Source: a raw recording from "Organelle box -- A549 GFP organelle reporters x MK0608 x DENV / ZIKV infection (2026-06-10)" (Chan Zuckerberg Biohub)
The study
Live A549 human lung adenocarcinoma cells, each well carrying one GFP organelle marker and one mCherry virus reporter, are imaged with no infection or with dengue or Zika virus, in DMSO (vehicle) or MK-0608, an inhibitor of viral genome replication.

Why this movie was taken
It is one field of well 03, uninfected with DMSO, a control for the infected and drug-treated wells. Top left: GFP-TOMM20, marking the mitochondrial outer membrane. Top right: label-free phase, one plane. Bottom left: mCherry pAL17, a Zika translocation sensor; from general knowledge, such sensors are anchored in the endoplasmic reticulum and move into the nucleus once cut by the viral protease. Bottom right: merge, GFP green, mCherry magenta. Spinning-disk confocal, 0.352 µm per pixel; only 4 frames, at 0, 6, 12 and 18 h after the first, so cells can move, divide or detach unseen between frames. GFP is a maximum projection that may not span the cells' whole depth. Fluorescence is shown at gamma 0.7 with fixed contrast; the brightest parts can saturate. Bleaching, drift and focus are uncorrected. Fields of one well may overlap and are not independent replicates.

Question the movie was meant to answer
Without virus or drug, how do the cells, their mitochondria and the sensor signal look, and does any of this change over 18 h?

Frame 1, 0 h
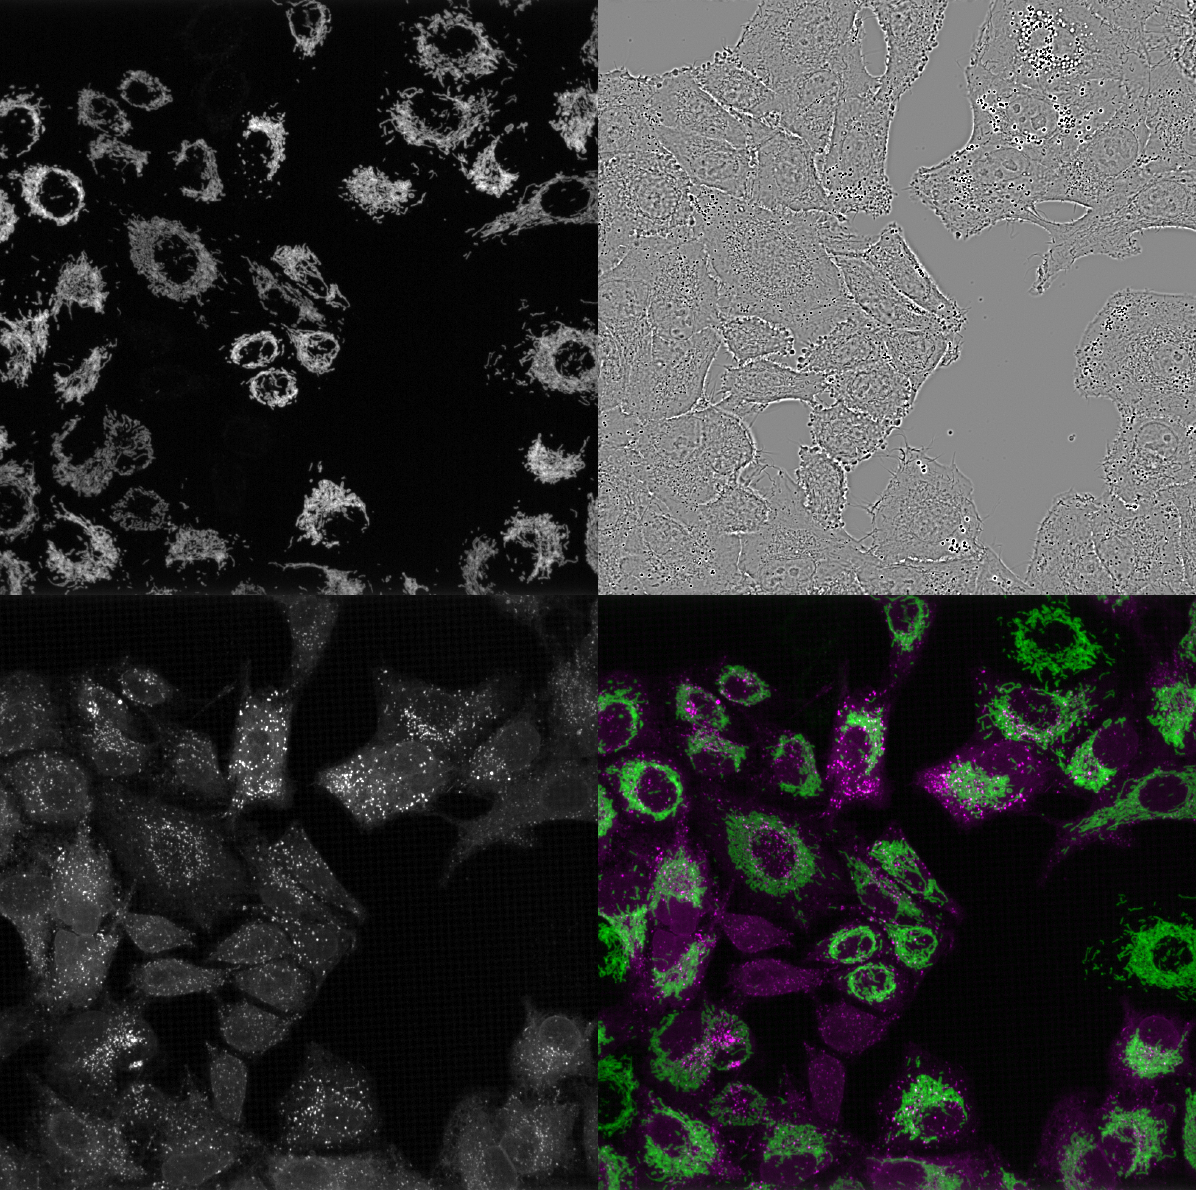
A549 cells are lung adenocarcinoma cells that grow as a loose, motile epithelial sheet; here they spread flat against neighbours and border open, cell-free ground, about a sixth of the field. TOMM20 is part of the import receptor complex in the mitochondrial outer membrane, so its GFP tag outlines the network that fusion, fission and microtubule transport keep shaping. The pAL17 sensor should stay tethered to the ER until a viral protease frees it to enter the nucleus. With neither virus nor drug, this well tests how far mitochondria and sensor drift on their own over 18 h.

No cell is rounded up for mitosis. Several small central cells, though, are compact, with thick, beaded margins, probably contracted or not yet fully spread. Mitochondria form threads and short rods packed around or to one side of the nucleus, with scattered pieces farther out. Expression is uneven: four of the compact cells carry sensor but only a very faint GFP-TOMM20 ring, while a large cell across the gap shows the reverse. The sensor forms a faint cytoplasmic haze plus bright puncta, probably lysosomal or aggregated mCherry. Some nuclear regions are not clearly darker than the cytoplasm, so faint nuclear signal alone cannot indicate cleavage. Two cells hold many refractile granules, perhaps lipid droplets or vacuoles, showing that uninfected cells already vary.

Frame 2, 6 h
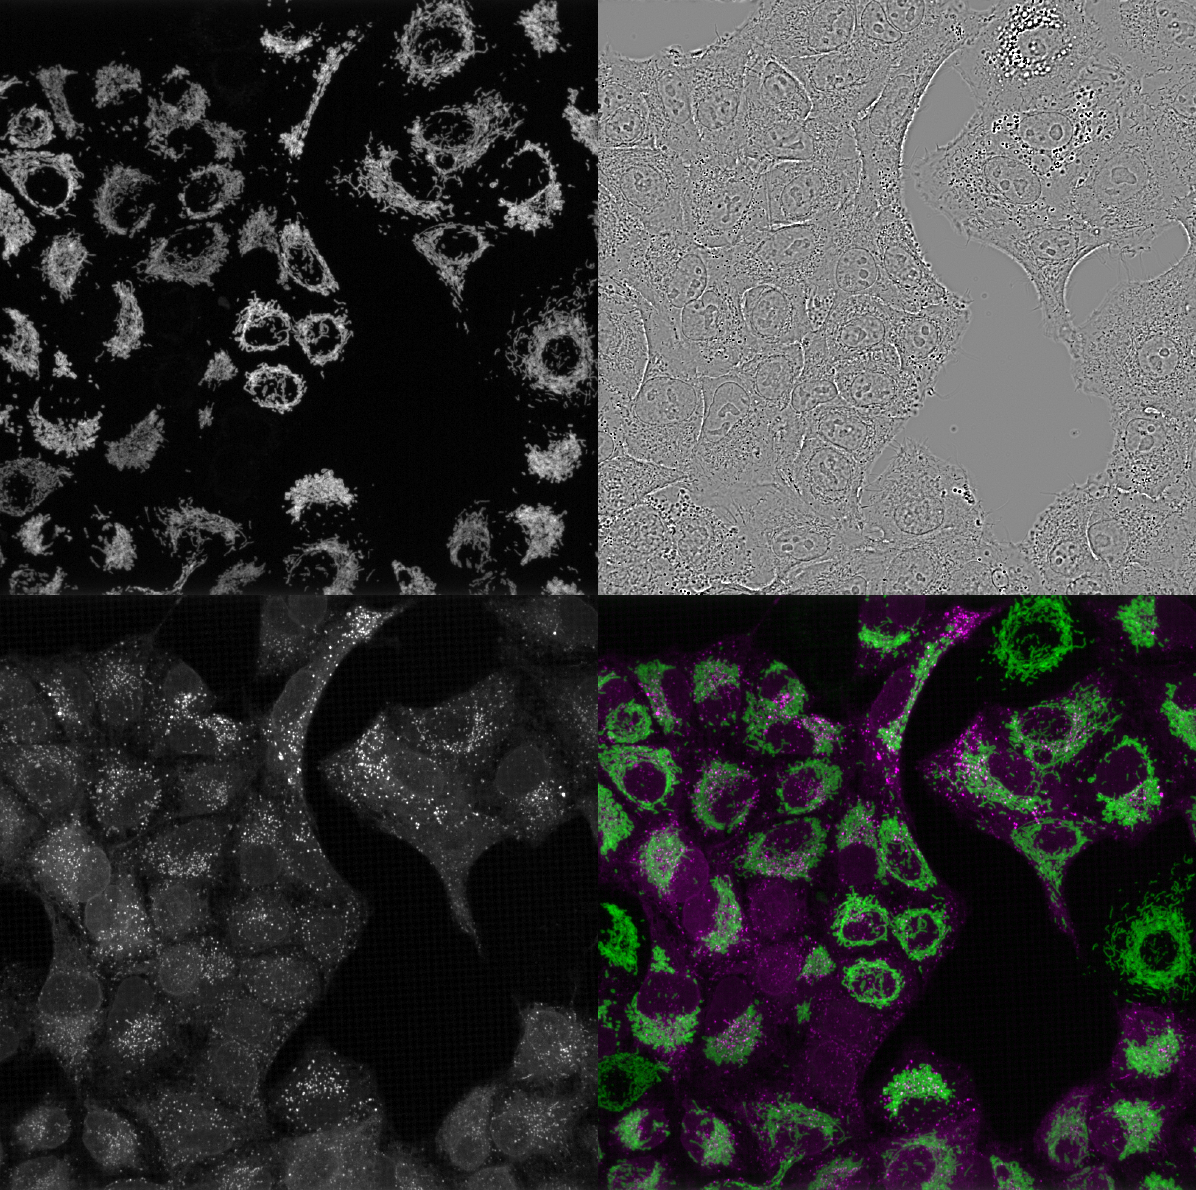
The sheet has kept remodelling by spreading and migration, and open ground has fallen from about 18% to 12% of the field. The compact central cells have flattened: their beaded margins are gone and they now fit against neighbours, closing the small hole on the sheet's lower edge, while narrow slits higher in the sheet have closed too. A tapering cell from the upper right group now reaches the large GFP-TOMM20-bright cell across the gap. The facing edge has become a smooth concave arc bordered by a stretched, sensor-rich cell, and the upper right group's thin leading lamella lies only a few micrometres from it. Such arcs often reflect actomyosin tension, which is only a guess here. The left side looks more crowded, perhaps through crowding in or unseen divisions; no cell is obviously in mitosis.

Mitochondria remain threads and short rods. The central trio keeps its perinuclear rings, while the isolated cell below packs them into a tighter crescent of short pieces, probably tracking its polarity and shape rather than stress.

Sensor puncta persist, the brightest about 15% dimmer. Many nuclei show as smooth discs about as bright as the surrounding haze, as they did before; the flatter cells only make them easier to see. Without virus this is baseline, from overlying ER, thickness or leaked sensor. Both granule-filled cells persist.

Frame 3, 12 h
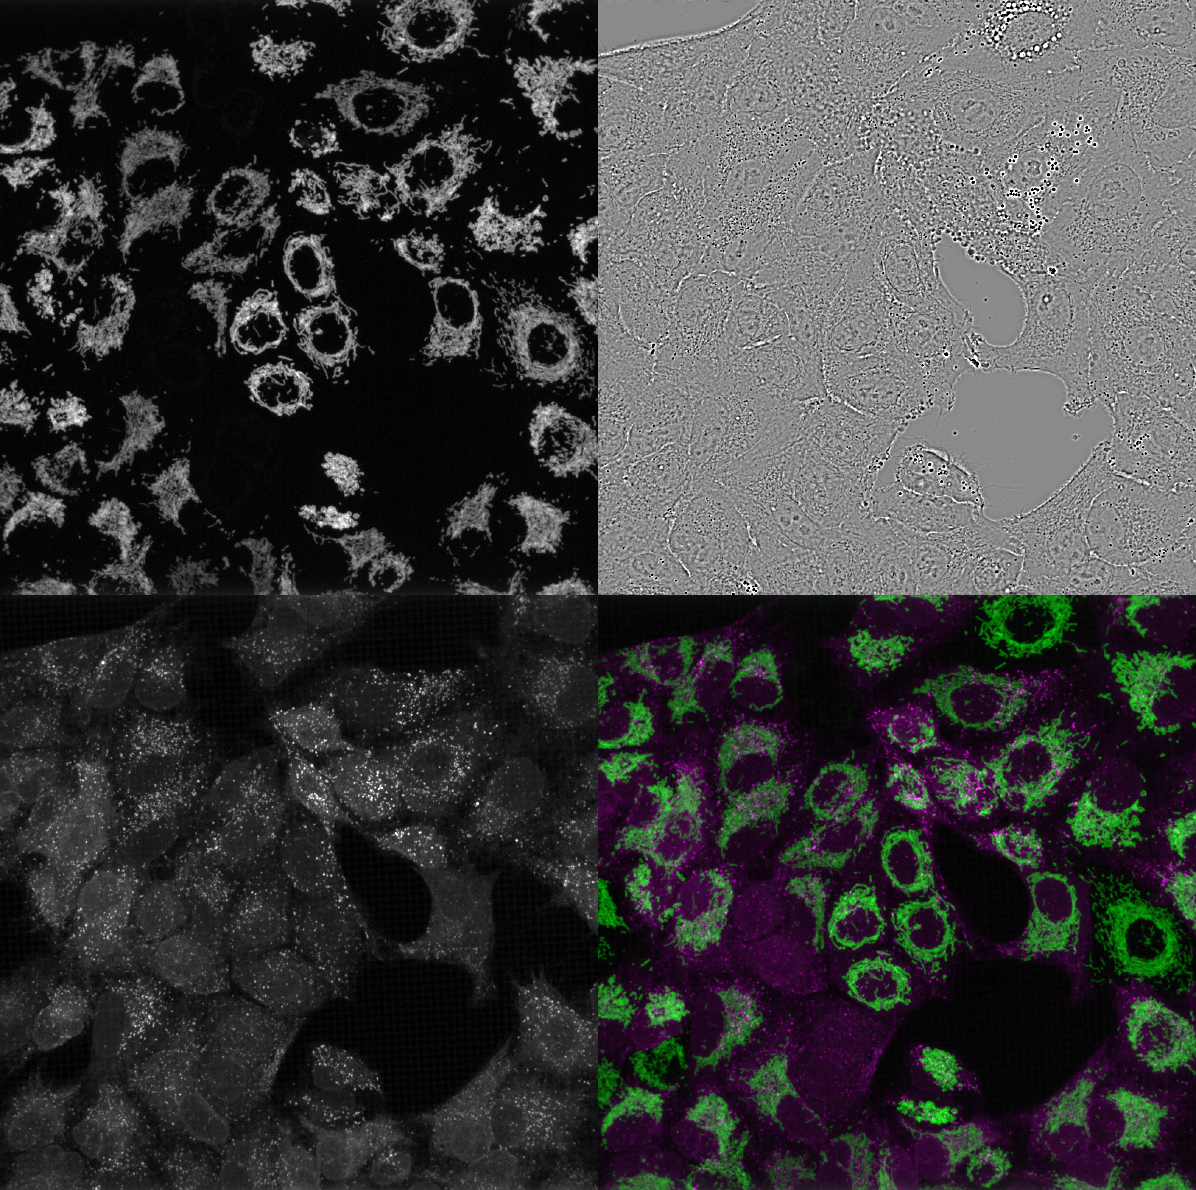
The two facing parts of the sheet have met, and open ground is down to about 6% of the field. Over this interval the upper right group advanced until it abutted the once-smooth arc, so the wide gap is now two smaller holes divided by a bridge of cell at the formerly tapering cell. Both sides probably crawl and spread into free ground, and the concave hole margins fit either tension or uneven crawling. Along the new seam lie four small sensor-bright cells with compact mitochondria, where two larger sensor-bright cells faced each other at 6 h; two unseen divisions would explain this, though compression or movement could contribute.

The isolated cell has very probably divided since 6 h. A continuous cell border now runs between two tight clumps of short, rounded mitochondria, each body has its own nuclear disc, and the sensor puncta are split between them. Mitochondria are shared out to daughters at division and can stay compact while the daughters respread.

Elsewhere threads and perinuclear rings persist, including the central trio and the neighbour above, so network shape is broadly stable. Sensor puncta keep their number per cell area and their size, but the brightest are now almost 30% dimmer than at 0 h while the haze holds steady. Bleaching alone should dim both unless new sensor refills the haze; sharing puncta among daughters, or slow turnover, may contribute. Nuclei show no clear gain. One granule-filled cell's granules now scatter widely near the seam.

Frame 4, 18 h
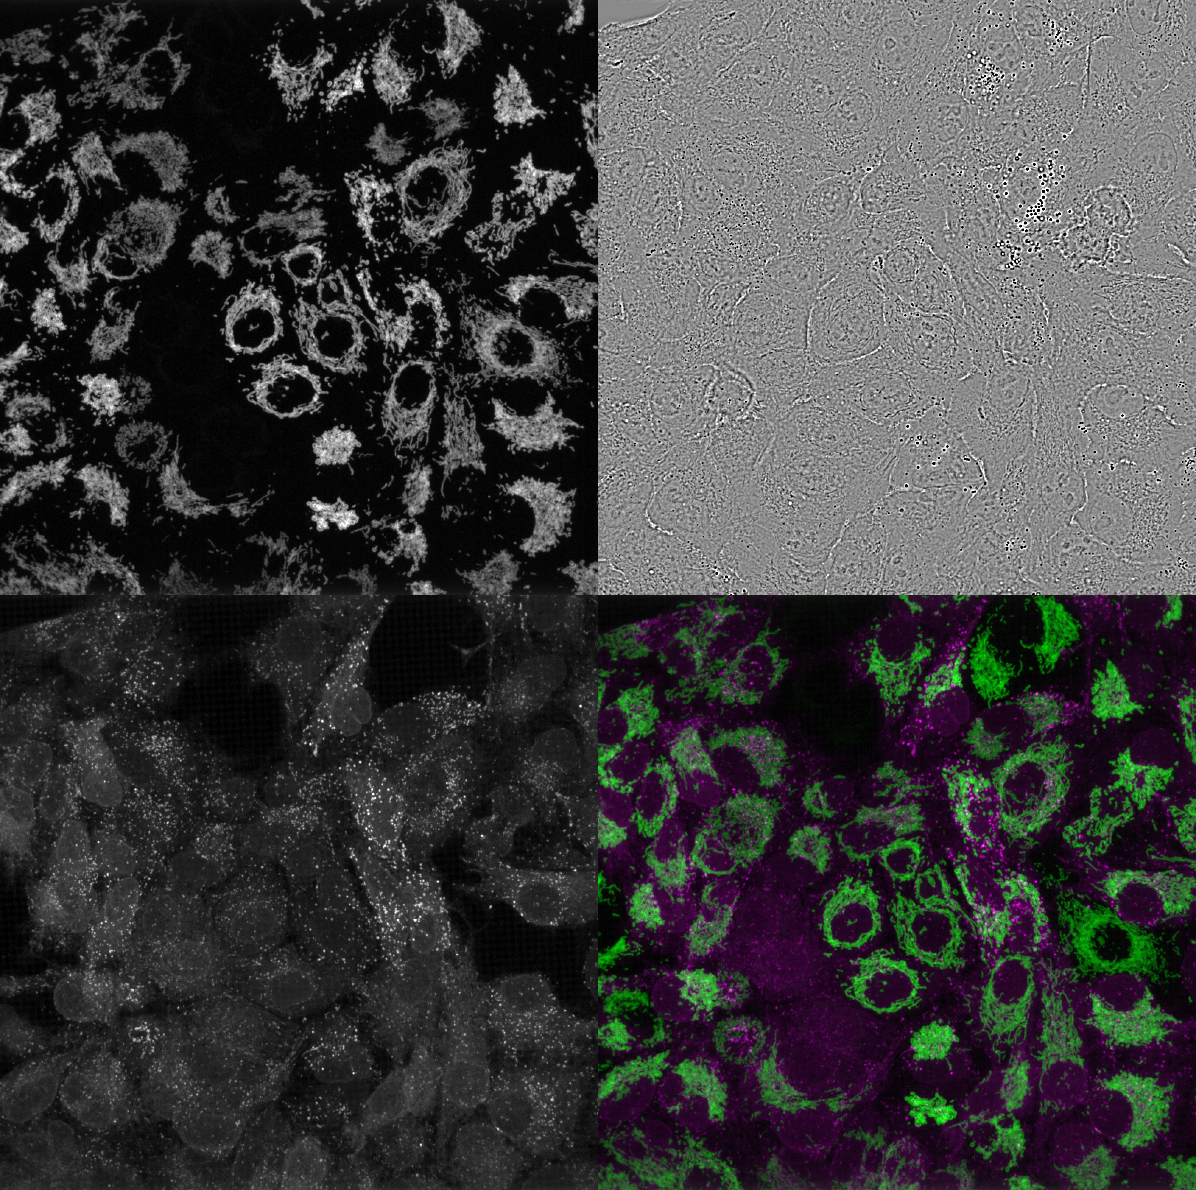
The sheet has closed both remaining holes and now covers nearly all the ground except a small upper left corner, completing the gap closure seen since 6 h. Cells bordering the holes probably crawled and spread inward. Sensor-rich, elongated cells now fill much of the space, and one elongated cell beside them has mitochondrial threads aligned with its long axis, consistent with mitochondria following stretched microtubule tracks.

Division also adds cells. Two smaller mitochondrial rings, each around its own nucleus, replace the single ring of the neighbour above the central trio, which keeps its own rings. To the left, two small cells with equally dim mitochondrial rings lie where one dim crescent was. Beside the granule-filled cell near the old seam, a pair of small cells with beaded mitochondrial strings replaces one cell with a large nucleus. That pair and one of the small dim-ringed cells have thick, rough, refractile outlines, probably daughters not yet respread; ruffling or blebbing from stress is less likely but not excluded. The two cells from the formerly isolated one, now enclosed, keep compact clumps. The uppermost granule-filled cell now shows two nuclei side by side, with mitochondria and granules on the outer flank of each, so it has divided or become binucleate.

Sensor puncta persist, and nuclei still show no field-wide gain. Without virus or drug, mitochondria rearrange with cell shape and division but show no general fragmentation, so individual compact networks or faintly labelled nuclei are poor evidence of infection.

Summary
A549 cells form a motile epithelial sheet that fills open ground by crawling, spreading and dividing, while their mitochondria follow changes in cell shape and position. Open ground fell from about 18% of the field at 0 h to 12%, 6% and 0.2%. By 6 h, compact, beaded central cells had flattened and closed the small hole beside them, a tapering cell had reached across toward the GFP-TOMM20-bright cell, and the opposite margin formed a smooth arc. By 12 h the fronts had met, leaving two holes. By 18 h cells had closed both, leaving only a corner open.

Mitochondria stayed as threads, short rods and perinuclear rings. The area they cover grew by about half at unchanged GFP brightness, as expected if labelled cells grow, multiply or move in. One cell below the central trio very probably divided between 6 and 12 h, and three other cells gave way to pairs by 18 h, though no cell was caught in mitosis. The sensor stayed as haze and puncta. Puncta kept their density and size, but the brightest dimmed by about 30% over 18 h, starting before 6 h, while the haze held steady.

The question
The movie answers much of it. Cells stay attached and become confluent, without visible widespread rounding or loss; three rough-edged cells at 18 h look like recent daughters. Mitochondria show no general fragmentation: threads and rings appear in all four frames, alongside compact networks from 6 h. Sensor expression varies among cells. Nuclei stay about as bright as their surroundings (sampled medians about 1.1 at 0 h, 0.95 at 6 h and 0.9 at 18 h).

This differs from the translocation seen with virus. In two Zika-infected vehicle fields of the experiment, about 20 or more spots per field, mostly filled nuclei, exceed three times their surroundings by 12 to 18 h, against four or fewer, not clearly nuclei, in this field and two others of its well. Weak cleavage cannot be excluded, because overlying ER, cell thickness or leaked mCherry (which can enter nuclei without virus in HeLa cells, PMC13399571) adds nuclear signal. Puncta also dimmed in the two other fields. Bleaching alone would also dim the haze unless synthesis replaced it. mCherry resists lysosomal proteases and can accumulate there after cleavage from a fusion (PMC10085801), so the puncta may be a lysosomal store diluted by division, but this is a guess. Four frames of one field cannot give division rates or well-to-well variation.

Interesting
1. The uppermost granule-filled, sensor-poor cell has one mitochondrial ring through 12 h, then two nuclei side by side at 18 h, each flanked by a mitochondrial crescent and granules. Its nucleus has probably divided and its granules been shared; whether the cell split or is binucleate is open. Imaging every 10 minutes with a DNA dye and a membrane marker would tell; BODIPY and LysoTracker would separate lipid droplets from acidic vacuoles.

2. The central trio keeps three perinuclear rings throughout, and the rings widen over the movie, enclosing roughly 140 to 190 µm² at 0 h and 260 to 330 µm² at 18 h. They may be related cells growing or flattening between divisions; identity is fairly secure, kinship a guess. Lineage tracking with a FUCCI cell-cycle reporter and volume measurements would test this.

3. Expression mosaicism persists: GFP-poor, sensor-positive cells lie near the trio, while the large GFP-bright cell stays sensor-poor, and some ground covered by cells is nearly dark in both channels. The GFP-poor cells keep very faint mitochondrial rings, so weak expression is more likely than complete loss of the tag, unless the rings are autofluorescence. Sorting, regrowing and genotyping these classes would test silencing. Sensor-poor cells could hide infection from the reporter.

